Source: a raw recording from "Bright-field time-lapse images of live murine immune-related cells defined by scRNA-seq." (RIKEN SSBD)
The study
Single live mouse cells were filmed in bright field, then isolated by an automated cell picker and profiled by single-cell RNA sequencing, which assigned each cell's type. One set covers three cell lines (T cell, leukemia, hematopoietic progenitor), the other primary blood CD4+ T, CD8+ T and B cells.

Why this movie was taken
It is one of many recordings in a collection pairing images of live cells with sequencing-defined types; it was not chosen for any event. This cell was typed as the leukemia line; the three lines were imaged as a mixture (inferred from the file name). Greyscale transmitted light, Nikon Ti2-E, 20x, one focal plane; brightness is optical contrast and depends on focus, with no reporter. 30 frames, 1 min apart, 0 to 29 min. The field is 32 x 32 µm, enlarged 4x to 0.08 µm per pixel, so fine detail is limited. The crop appears re-centred on the cell (inferred), so travel cannot be measured and surroundings may shift. Other cells in view are of unknown type. No treatment or control is recorded; medium, temperature and substrate are unknown.

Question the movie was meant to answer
The record states none specific to this file; what can be asked is whether, and how, the cell's shape, outline and internal texture change over 29 min.

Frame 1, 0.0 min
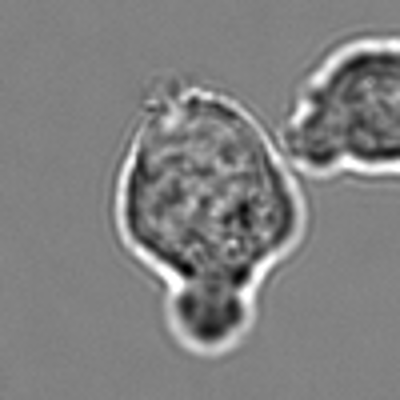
This is a single mouse leukemia cell, typed by sequencing after filming and probably still in suspension or only loosely attached. A contractile actomyosin cortex lies under its plasma membrane, enclosing the nucleus and a cytoplasm crowded with organelles. In leukocyte-like cells generally, myosin tension in this cortex pressurises the cytoplasm. Where the cortex weakens or detaches the membrane swells into a bleb, and where actin polymerises it pushes out ruffles. With no reporter, only refractive contrast reveals these parts, so the recording asks how outline and texture change over 29 minutes.

The cell is already polarised rather than round. Its main body, about 15 µm wide, tapers to a neck and continues into a smooth, rounded bulge about 6 µm across, with cytoplasm apparently continuous between them. The bulge lacks the coarse granules of the body, as expected if the neck holds back larger organelles. It could be a large bleb or a uropod-like rear; unequal division or early death are less likely but not excluded. The opposite end carries small, irregular projections, possibly actin ruffles. The granular body and intact edge suggest a living cell, though one frame cannot show which end leads. A neighbour of unknown type lies close by.

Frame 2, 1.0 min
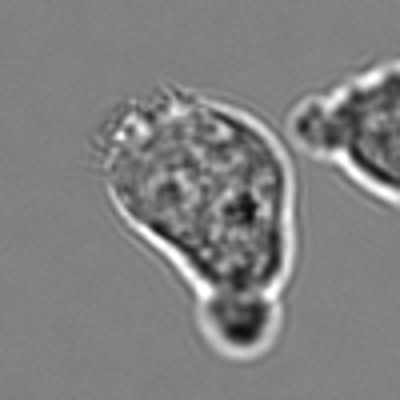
The cell is strengthening its front-rear polarity. Within a minute the ruffled zone roughly doubles, from about 4-5 µm to 9-10 µm of edge, and its bright refractile rim gives way to fine, irregular projections. Such a thin, uneven margin fits actin polymerising into ruffles or a low lamella, probably driven by Rac and Arp2/3 as in other leukocytes, which makes this end the likely front.

Behind it, the flanks straighten and the body narrows steadily toward the neck, turning the cell pear-shaped. Myosin contraction of the rear and side cortex could do this, pushing cytoplasm forward. The smooth bulge persists at similar size behind its constriction, opposite the ruffles. This favours a uropod-like rear over a brief bleb, though one minute cannot settle it. Dark material now sits at the neck, perhaps organelles crowding there. The neighbour's near end has also become a rounded knob, so this behaviour may not be unique to this cell.

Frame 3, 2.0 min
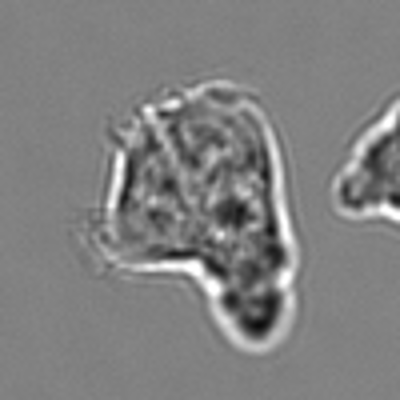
The cell is splitting its broad front into several protrusive sites while keeping its rear. A new fringed margin extends from the front-side corner nearest the bent flank, and a thin, smooth arc rises about 1 µm beyond an inner contour next to the older ruffles. The fringes fit Arp2/3-driven actin ruffles; the arc could be a lamella or a shallow bleb lifting off the cortex. Between the fringed sites the edge has become straight and strongly refractile, as if protrusion stopped there and the cortex tightened.

The flank now folds sharply into the tail, probably because the front spreads sideways while myosin holds the neck. The rear bulge has become more conical but stays about as wide, and dark, organelle-like clumps now lie on both sides of the constriction. Such persistence further favours a uropod-like rear over a transient bleb, and the neck no longer looks like a strict barrier to organelles. The neighbour's gap widens from about 1 to 4 µm, so these changes do not depend on contact.

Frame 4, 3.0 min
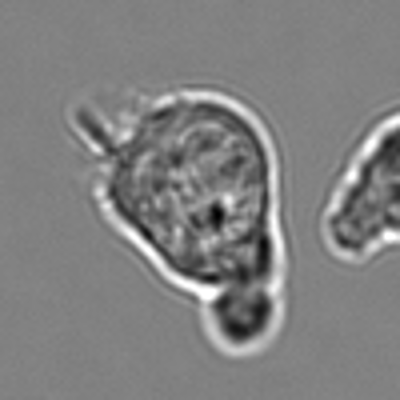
The cell is consolidating its competing protrusions into one front and rounding up behind it. The fringed margin at the flank-side corner has withdrawn, and the folded flank is now a smooth slope with a refractile rim, probably because myosin tension in the cortex pulled that corner in. The double contour beside the older ruffles has become a single smooth edge. Either a bleb was reclaimed by new cortex or a thin lamella retracted.

At the end opposite the bulge, a finger about 5 µm long and 1.5-2 µm wide has appeared within a minute, with a faint, irregular veil at its side. It is too broad for a single filopodium. An actin-bundled projection or a ruffle fold seen edge-on seems likelier, though a narrow bleb remains possible.

The rear bulge is round again and still about 6 µm wide, joined through a sharp neck. Its persistence while the front reorganises further supports a stable, contractile rear. The dark inclusion in the rear half of the body is still there, looking more compact, which focus could explain.

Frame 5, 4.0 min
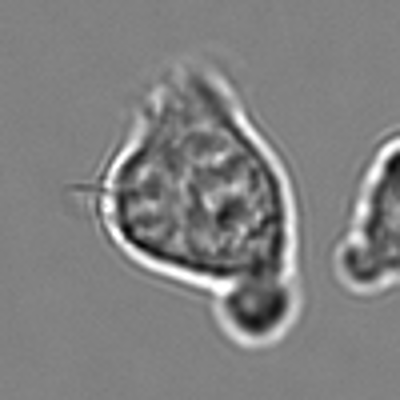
The cell is turning its front. The finger is gone, and the edge that carried it is now smooth and strongly refractile. The neighbouring edge, smooth and convex a minute ago, has grown into a tapering, fringed protrusion about 5 µm long and 8 µm wide at its base. This corrects the earlier reading that one front had been settled. More likely, Rac and Arp2/3 activity shifted sideways while the old site lost actin and rounded up under cortical tension. The protrusion's ragged, faint tip suits a ruffling lamella better than a smooth bleb.

A hair-thin process about 3 µm long remains on the old front's side. It could be a retraction fibre or filopodium, perhaps left by the collapsed finger.

The rear bulge and its sharp neck barely change, so the rear outlasts this redirection, as expected for a uropod. The dark inclusion stays in the rear half but looks more diffuse, possibly from focus. The neighbour now has a small, constricted knob too.

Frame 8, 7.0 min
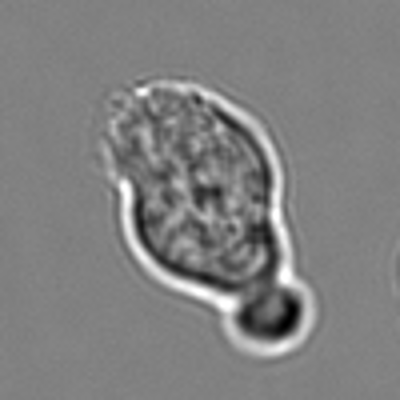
The cell is swinging its front from side to side before bringing it roughly opposite the tail. By 5 min the protrusion made at 4 min had collapsed to a smooth edge with a few short spikes, perhaps retraction fibres, while ruffles rebuilt on the previous side, so the turn I described did not last. At 6 min ruffles spanned both sites; now they occupy one compact front. Such switching suggests competing Rac/Arp2/3-driven actin zones, with one winning for now.

At 5 min a smooth inner arc set a rounded domain, about 9-10 µm across, apart from the cytoplasm feeding the ruffles. This may be the nucleus coming into focus, with the dark inclusion inside or over it. That inclusion has stayed visible since 0 min, about 8-11 µm from the bulge.

Since 5 min the body has narrowed from about 15 to 12 µm, and one flank dips in ahead of the tail. Lateral myosin contraction could squeeze cytoplasm forward this way. Granular contents have drawn back from the neck, leaving a pale bridge to the unchanged bulge. This does not single out a uropod, because lysosomes gather in the uropod of migrating dendritic cells (PMC8184920), so a persistent bleb stays possible. The neighbour is now farther away, but which cell moved cannot be told.

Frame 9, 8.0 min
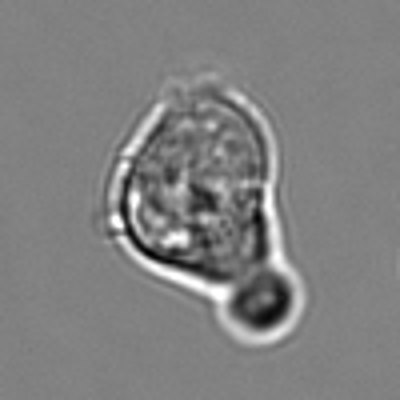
The cell is moving its front sideways again, so the compact front I described at 7 min won only briefly. The edge that carried those ruffles is now mostly smooth and refractile, with a small notch and a short spiky remnant lower on that flank, perhaps retraction fibres. A faint, fringed protrusion about 5 µm wide has formed at the formerly smooth neighbouring edge. Actin assembly has probably died down at one site and started at the next, letting cortical tension round up the old one.

The body is shorter, by roughly 2-2.5 µm along its former long axis, as expected when a lamella is withdrawn. Its texture now reaches the neck, where a pale bridge had separated granules from the bulge; cytoplasm may have moved back as the front retracted. A bright patch about 2 µm across appears near the rear flank, possibly a vesicle or droplet coming into focus. The bulge keeps its size and constriction, so the rear still outlasts each front.

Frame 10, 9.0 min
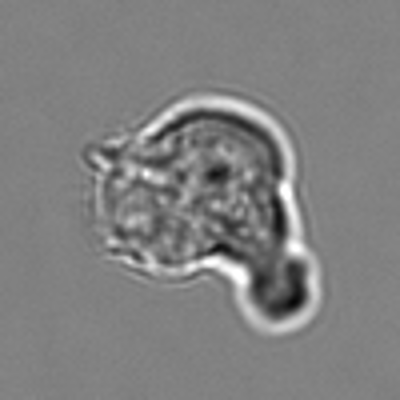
The cell has thrown its front back to the side it had just abandoned, so the sideways move I described at 8 min was another brief excursion. The faintly fringed edge has become smooth and strongly refractile. The flank that held only a few spikes now carries a front about 8 µm wide, with a thin, flat margin between a folded projection 2-3 µm long and ragged ruffles. The spikes may have marked leftover actin sites that reignited, rather than just retraction fibres. Arp2/3-driven assembly probably spread there while the old front lost actin and rounded under tension.

The body now bends: the flank between the new front and tail has turned from convex to concave, as lateral spreading against a held neck would produce. The tail stays in place, which argues against simple rotation of the whole cell. Its dark contour now opens toward the body, with paler material between, supporting continuous cytoplasm through the neck and a uropod-like rear. The bright patch near the rear flank is gone, perhaps because it moved or left focus.

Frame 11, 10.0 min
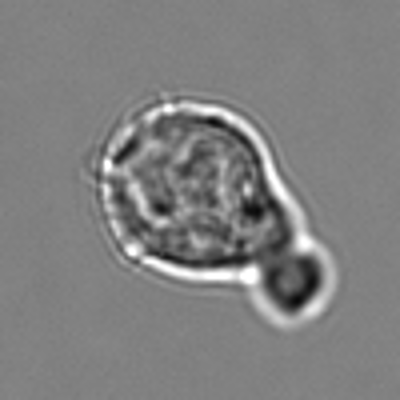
The cell has withdrawn its side-directed front and straightened into line with its tail, so this front also lasted only about a minute. The folded projection and ragged ruffles are gone. A smoothly curved margin replaces them, with a thin, beaded rim over roughly 12 µm and a few hair-thin spikes, perhaps retraction fibres or small filopodia. Actin assembly probably dropped there and cortical tension rounded the edge; the beads may be residual ruffles or tiny folds of slack membrane.

The flank that was concave is now gently convex, while the opposite flank has flattened and dips toward the neck. This reciprocal change fits the bend relaxing once lateral protrusion stopped pulling. The tail stays about 6 µm wide behind a sharp neck, further supporting a stable, uropod-like rear.

Inside, one dark inclusion lies near the neck and another toward the front. Organelles may have shifted as cytoplasm flowed back, but focus prevents matching them to the earlier inclusion.

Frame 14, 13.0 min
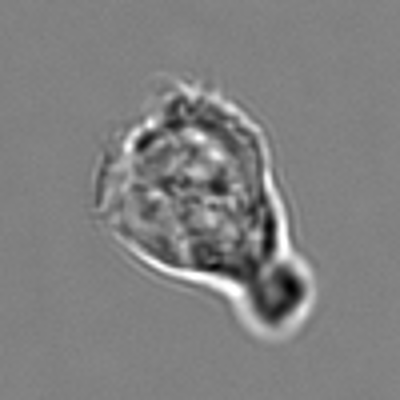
The cell is pulsing its front, extending and withdrawing it while the rear holds. At 11 min ruffles and a short spiky process covered the margin that was beaded at 10 min, so those beads were probably residual actin sites. By 12 min that edge had rounded up to a few spikes, and now protrusion has returned on a wider front: ruffles with hair-thin filaments over about 9 µm, plus a separate thin sheet reaching 2-3 µm beyond the granular body on the adjacent flank. Waves of Arp2/3-driven actin followed by inhibition or cortical contraction could explain this alternation since 9 min. Its two-minute period is the shortest that one-minute sampling can show, so the true cycle may be faster.

The body stays close to 13 µm wide across the tail axis as this front spreads, so the new protrusion needs no squeezing of the whole body; local actin assembly can account for it. One side of the neck has opened from a sharp notch into a smooth slope, yet the bulge stays about 6 µm wide. The uropod-like rear therefore persists, but its constriction can change.

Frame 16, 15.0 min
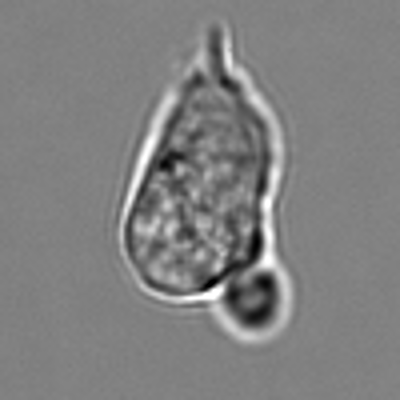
The cell is overturning its polarity: it abandons the old front and pushes its body out beside the tail. By 14 min the ruffles had collapsed to a smooth, refractile edge, and a clear, granule-free lobe about 4-5 µm wide had swelled next to the neck, outside a sharp inner contour. By 15 min that contour is gone and granular cytoplasm fills a broad, round end there. A bleb fits best: membrane lifts from the cortex, then pressurised cytoplasm follows. A thin lamella that later filled remains possible.

The former front now tapers to a finger about 5 µm long and 1.5 µm wide. It could be a retraction process, as in a new rear, or another brief actin projection.

The bulge keeps its size but now hangs off the side of the broad end, with a dark body edge running across the junction. This weakens my uropod reading: it may be a persistent, pinched bleb or even an attached fragment, and cytoplasmic continuity is no longer evident.

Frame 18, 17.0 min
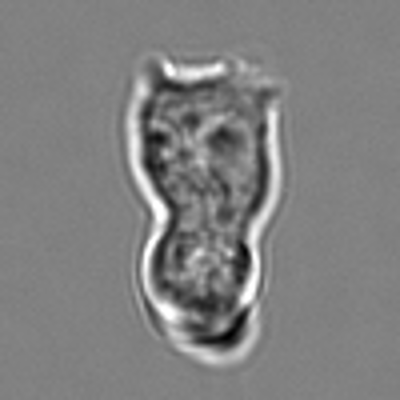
The cell gives up its rear-side advance and protrudes from the old front again, so the polarity reversal I described at 15 min did not last. At 16 min a thin, faint-edged lobe with ragged folds spread about 5 µm sideways beside the bulge, while the finger shrank to short spikes. That ragged margin looks more like an actin-driven lamella than a simple bleb, although a bleb may have started it. By 17 min the lobe has withdrawn, and the old front is broad, with a fringed ruffle at one corner, a blunt horn at the other and a tight, concave edge between.

The body now narrows to a waist about 7 µm wide, near where the lobe joined it. Ring-like myosin contraction probably squeezed cytoplasm both ways; cytokinesis seems less likely without prior rounding.

The round bulge has become a crescent cap across the rear. It may be opening into the body, or sliding under it; one focal plane cannot distinguish these.

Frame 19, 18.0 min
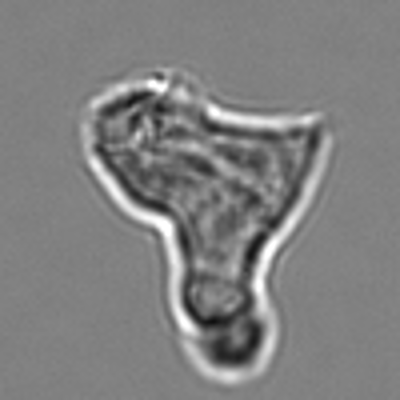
The cell drives its contents forward and spreads its front sideways. In one minute the front widens from about 12 to 19-20 µm, while the rear half behind the waist shrinks from a lobe about 9 µm wide to a stalk about 7 µm wide. Myosin contraction of the rear cortex could squeeze cytoplasm forward as actin pushes the front corners apart. The cell's projected area also grows by about 15%, so the front is probably flattening as well as filling. The emptying makes the waist an unlikely cleavage furrow.

The two front corners have swapped character: the blunt horn has become a broad, folded lobe edged with ruffles, and the formerly fringed corner is now a smooth point. The taut concave edge between them suggests cortex under tension, perhaps anchored at the corners. Oblique streaks inside may be membrane folds or stretched organelles.

The rear crescent is a round bulge about 6 µm across again, so it did not merge into the body. The stalk ends beside it in a pale, rounded pouch about 5 µm wide, outlined by its own dark contour and lying partly over the bulge. Such overlap probably made the bulge look like a cap, and it leaves continuity between stalk and bulge unresolved.

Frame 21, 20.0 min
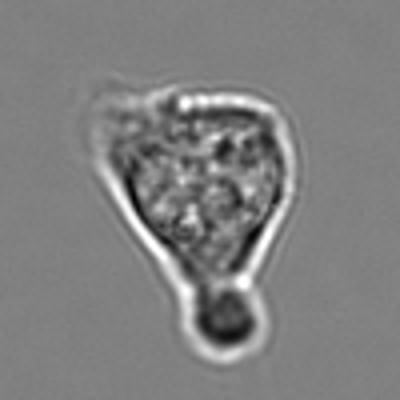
The cell collapses its wide two-cornered front, rounds up its body and keeps a single protrusive corner. Most of this happens by 19 min: the smooth point retracts, the front narrows from about 19-20 to 14 µm, and the taut concave edge bows outward. If that corner was anchored, it released within a minute, letting cortical tension round the edge. The opposite corner first raises a narrow fold beside ragged ruffles, then by 20 min bears a faint, fringed sheet about 5 µm across, probably Arp2/3-driven actin in a ruffling lamella.

The oblique streaks give way to rounded granules, as expected if membrane folds or stretched contents relaxed. A bright inclusion in the rear half stays visible at 19 and 20 min, possibly a vesicle.

The stalk becomes a cone ending in a sharp neck, and the bulge stays about 6 µm wide. The dark contour across their junction vanishes, so it was more likely overlap or a fold than a partition. This favours a uropod-like rear over an attached fragment, without proving continuity.

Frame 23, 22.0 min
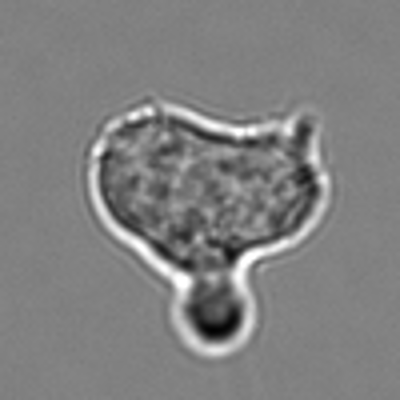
The cell moves its protrusive activity to the opposite front corner, then spreads across its tail axis. By 21 min the fringed sheet has collapsed into a smooth, refractile edge, while a cluster of tiny beads and spikes appears at the other corner. By 22 min that corner bears an upright projection about 3 µm long, probably an actin-rich fold or ruffle. The beads therefore look like an early actin assembly site rather than retraction remnants.

From 21 to 22 min the body widens from about 17 to 18.5 µm and shortens along its midline from about 14 to 12 µm, as the edge between the corners turns from convex to concave. Contraction of that edge could push cytoplasm sideways, though one focal plane cannot show volume. This repeats the two-cornered state of 18 min, but without the long stalk. The beaded rim at the abandoned corner suggests some actin activity is returning.

The bulge stays about 6 µm wide, and its dark contour opens toward the neck, further favouring a continuous, uropod-like rear.

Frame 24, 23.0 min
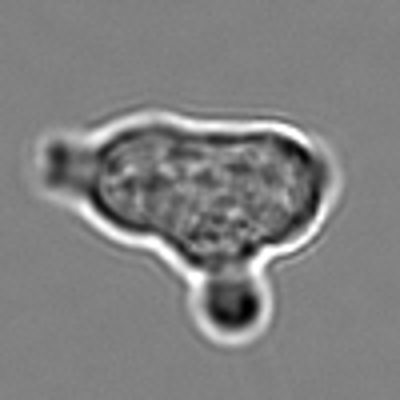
The cell moves its protrusive activity back to the corner it had abandoned, as the beaded rim there hinted at 22 min. A blunt, granule-free lobe about 4-5 µm long and 4 µm wide now extends from near the end of that rim. The granular body's dark edge still crosses its base. A sheet of crosslinked actin would keep organelles out this way; a fresh bleb is also possible, but the faint margin and squared, dark tip favour a lamella folded or lifted at its end.

At the opposite corner, the upright projection has collapsed into a smooth edge with a thin, pale rim, perhaps residual lamella or a shallow bleb. The body stays elongated across its tail axis, while its concave front flattens and a dip appears in the flank between lobe and tail, probably from local cortical contraction.

The bulge holds at about 6 µm. Coarse granules stop at the neck, with a paler bridge beyond, so the neck probably restricts organelles again without proving separation.

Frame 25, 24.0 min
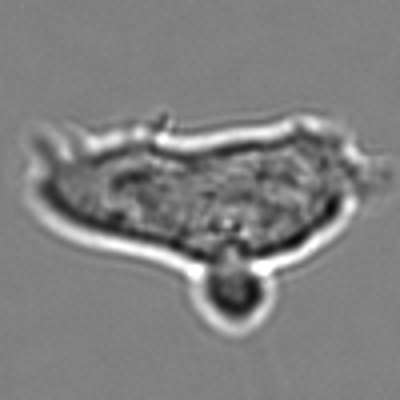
The cell now protrudes from both front corners at once, breaking the see-saw between them, and stretches across its tail axis. The corner that carried the blunt lobe has broadened into a tapered arm with oblique ridges along its edge. The dark boundary at the lobe's base has gone and cytoplasm extends into the arm, still with few granules near the tip. These ridges favour a folded, actin-driven lamella over the fresh bleb I left open at 23 min. At the opposite corner, the smooth rim has given way to ruffles and a faint, fringed process about 3 µm long, so Arp2/3-type assembly is probably active at both ends.

The granular body lengthens from about 18-19 to 24 µm, while its depth from front to neck falls by about 1-2 µm. Opposed pulling could stretch it this way, with tension straightening the front and smoothing the dipped flank; flattening may contribute.

The bulge stays about 6 µm wide behind its pale neck, with granules still gathered at the entrance, so the rear outlasts this stretch too.

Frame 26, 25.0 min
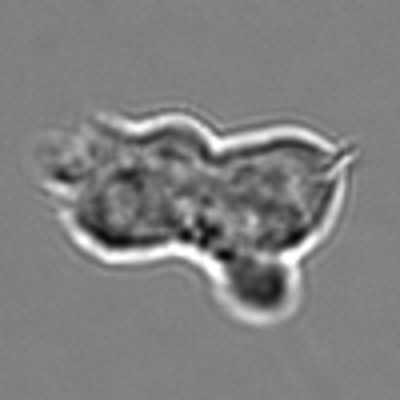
The cell ends its two-sided stretch and keeps one main protrusive corner. The ridged arm has become a faint, ruffled sheet about 3-4 µm long, which further supports a folded, actin-driven lamella. At the opposite corner, ruffles and the fringed process give way to a smooth, rounded edge crossed by a straight spike about 3 µm long, probably a retraction fibre or collapsed fold. Actin assembly has probably faded there, releasing the opposed pull.

The granular body shortens from about 24 to 22 µm and becomes two-lobed, with a sharp notch in its front edge and a shallower dip in the flank beside the tail. Local myosin contraction could indent both sides, or slack cortex could buckle as the stretch relaxes; the earlier waist resolved, so a division furrow remains unlikely.

The neck opens on the side of the dip from a notch to a slope, and dark granules line up at its entrance. The bulge stays about 6 µm wide while its inner contour fades, which favours continuous cytoplasm through a neck of variable width.

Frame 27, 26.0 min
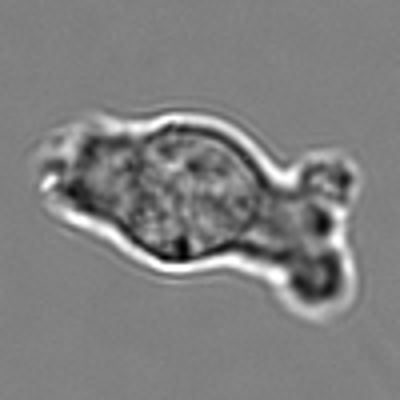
The cell empties the corner that lost its protrusion and pushes its contents toward the remaining front, so its rear now includes that corner as well as the tail. The broad granular lobe there has become a pale, nearly granule-free stalk about 6 µm wide, while granules fill a rounded body ahead of it. The dark granules that lined the neck at 25 min probably now lie on one flank, about 11 µm from the bulge instead of 6. Myosin contraction of the rear cortex could drive this within a minute, much like the forward emptying at 18 min. Projected area barely changes this time, so flattening is a poor explanation. This favours contraction over the simple buckling I left open at 25 min and again argues against a division furrow.

A smooth, dark arc bounds the granular domain where it meets the stalk. The domain is about 9-10 µm across, like the one outlined at 5 min, so it may be the nucleus, too stiff to enter the stalk, or just a packed organelle boundary. The straight spike has given way to a folded knob about 4 µm wide, perhaps collapsed lamella or a bleb. Beside it, the old bulge persists at about 5-6 µm, continuing the rear's stability. The opposite corner keeps its faint ruffles, now narrower.

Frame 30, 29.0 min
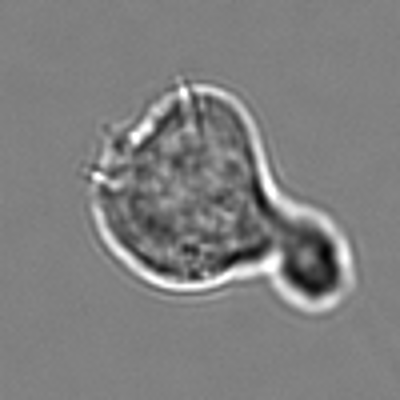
The cell reels in its stretched rear corner and rounds up, returning to one body with one tail. By 27 min the folded knob is absorbed, leaving a small shoulder, and the stalk shortens. The granular body broadens more steadily, from about 12 µm at 26 min to 14 at 27 and 15 by 29 min. The cell's projected area drops by about 15% in the first minute, so it probably thickens as it rounds. Cortical contraction probably drew that rear in, so the two-part rear I described at 26 min was temporary.

The front swings once more. Ruffles remain at the old front at 27 min; at 28 min a ragged fringe about 6 µm wide rises on the neighbouring edge, and by 29 min it has collapsed. A straight, beaded margin now runs between two spikes, probably residual actin folds or retraction fibres.

The inner arc at the stalk disappears as the body rounds, leaving its nuclear identity unresolved. A dark inclusion cluster stays near one flank. The tail bulge, still about 5-6 µm wide, outlasts every front over 29 min, favouring a uropod-like rear, though lasting adhesion or net migration cannot be shown.

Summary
This leukemia cell kept a long-lived rear bulge while its front repeatedly formed, failed and moved. As in other leukocytes, Rac and Arp2/3 probably drove actin into ruffles and folded lamellae, while myosin tension in the cortex rounded up abandoned sites and moved cytoplasm.

From 0 to 13 min, ruffles switched between neighbouring front sites, often within a minute, while the bulge stayed about 5-6 µm wide. At 14-15 min a clear lobe beside the tail filled with granules and the old front tapered to a finger, but by 17 min protrusion was back at the old front. At 17-18 min a waist formed, then the rear emptied forward as the front widened to about 19-20 µm. Protrusion then alternated between two front corners until both were active at 24 min, stretching the granular body to about 24 µm. One corner emptied at 26 min and was reeled in by 27-29 min, restoring one rounded body with one tail. Projected area was smallest at 14 min and about half as large again at 24 min, so the cell also flattened and thickened. No division or lysis was seen.

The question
The movie answers this clearly for outline and partly for mechanism and internal texture. The outline changes strongly and mostly reversibly: oval with a tail at 0 min, pear-shaped at 1, narrow at 7, tapered with a finger at 15, broad and two-cornered at 22, stretched at 24, rounded at 29. The bulge persists throughout, looking like a crescent only at 17 min, although its neck opens and closes.

Internal texture also changes: granules fill the region of the clear lobe by 15 min and leave the stretched corner at 26 min. One dark inclusion is visible every minute from 0 to 9 min, about 8-11 µm from the bulge, and a dark granule cluster probably persists from 23 to 29 min; finer granules cannot be followed, because focus and true movement are mixed. Actin and myosin roles are inferred from shape. A re-centred crop cannot show migration. Two of three other cells of this line, filmed the same way, also carry a pinched bulge in frames across the recording while their fronts change, and the third stays mostly rounded; one T-line cell and one progenitor stay nearly round. The behaviour therefore recurs in this line but is not universal.

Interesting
1. The rear bulge outlasts every front. It could be a uropod, a stabilised bleb or, less likely given its recurrence in sister cells, an attached fragment. I am confident it persists, and moderately favour a uropod; its lack of coarse granules counts slightly against this, because lysosomes gather in the uropod of migrating dendritic cells (PMC8184920). CD44 staining would help, since in T cells it marks uropods but not blebs, whereas phosphorylated ERM proteins appear on both (PMC2808253). Photobleaching a cytoplasmic dye across the neck would test continuity.

2. The front alternates between sites, with a possible two-minute rhythm at 9-13 min and a corner see-saw at 20-23 min. Competing actin zones could explain this: in neutrophil-like cells membrane tension limits secondary fronts (PMC4900667), and local Rac inhibition destabilises the existing one (PMC10553818). The switching is certain; the rhythm is weakly supported, because two minutes is the shortest period this sampling can show. Filming Lifeact and a Rac sensor every few seconds, with and without the Arp2/3 inhibitor CK-666, would test it.

3. Granular cytoplasm leaves a narrowing region at 18 and 26 min, suggesting contraction-driven flow. At 18 min projected area grew by about 15%, so flattening contributes; at 26 min it hardly changed, which makes flow the better reading there. I am moderately confident. A rounded domain about 9-10 µm across, outlined at 5 and 26 min, may be the nucleus. Volume imaging with a nuclear dye and a myosin reporter, with and without para-nitroblebbistatin, would test both.

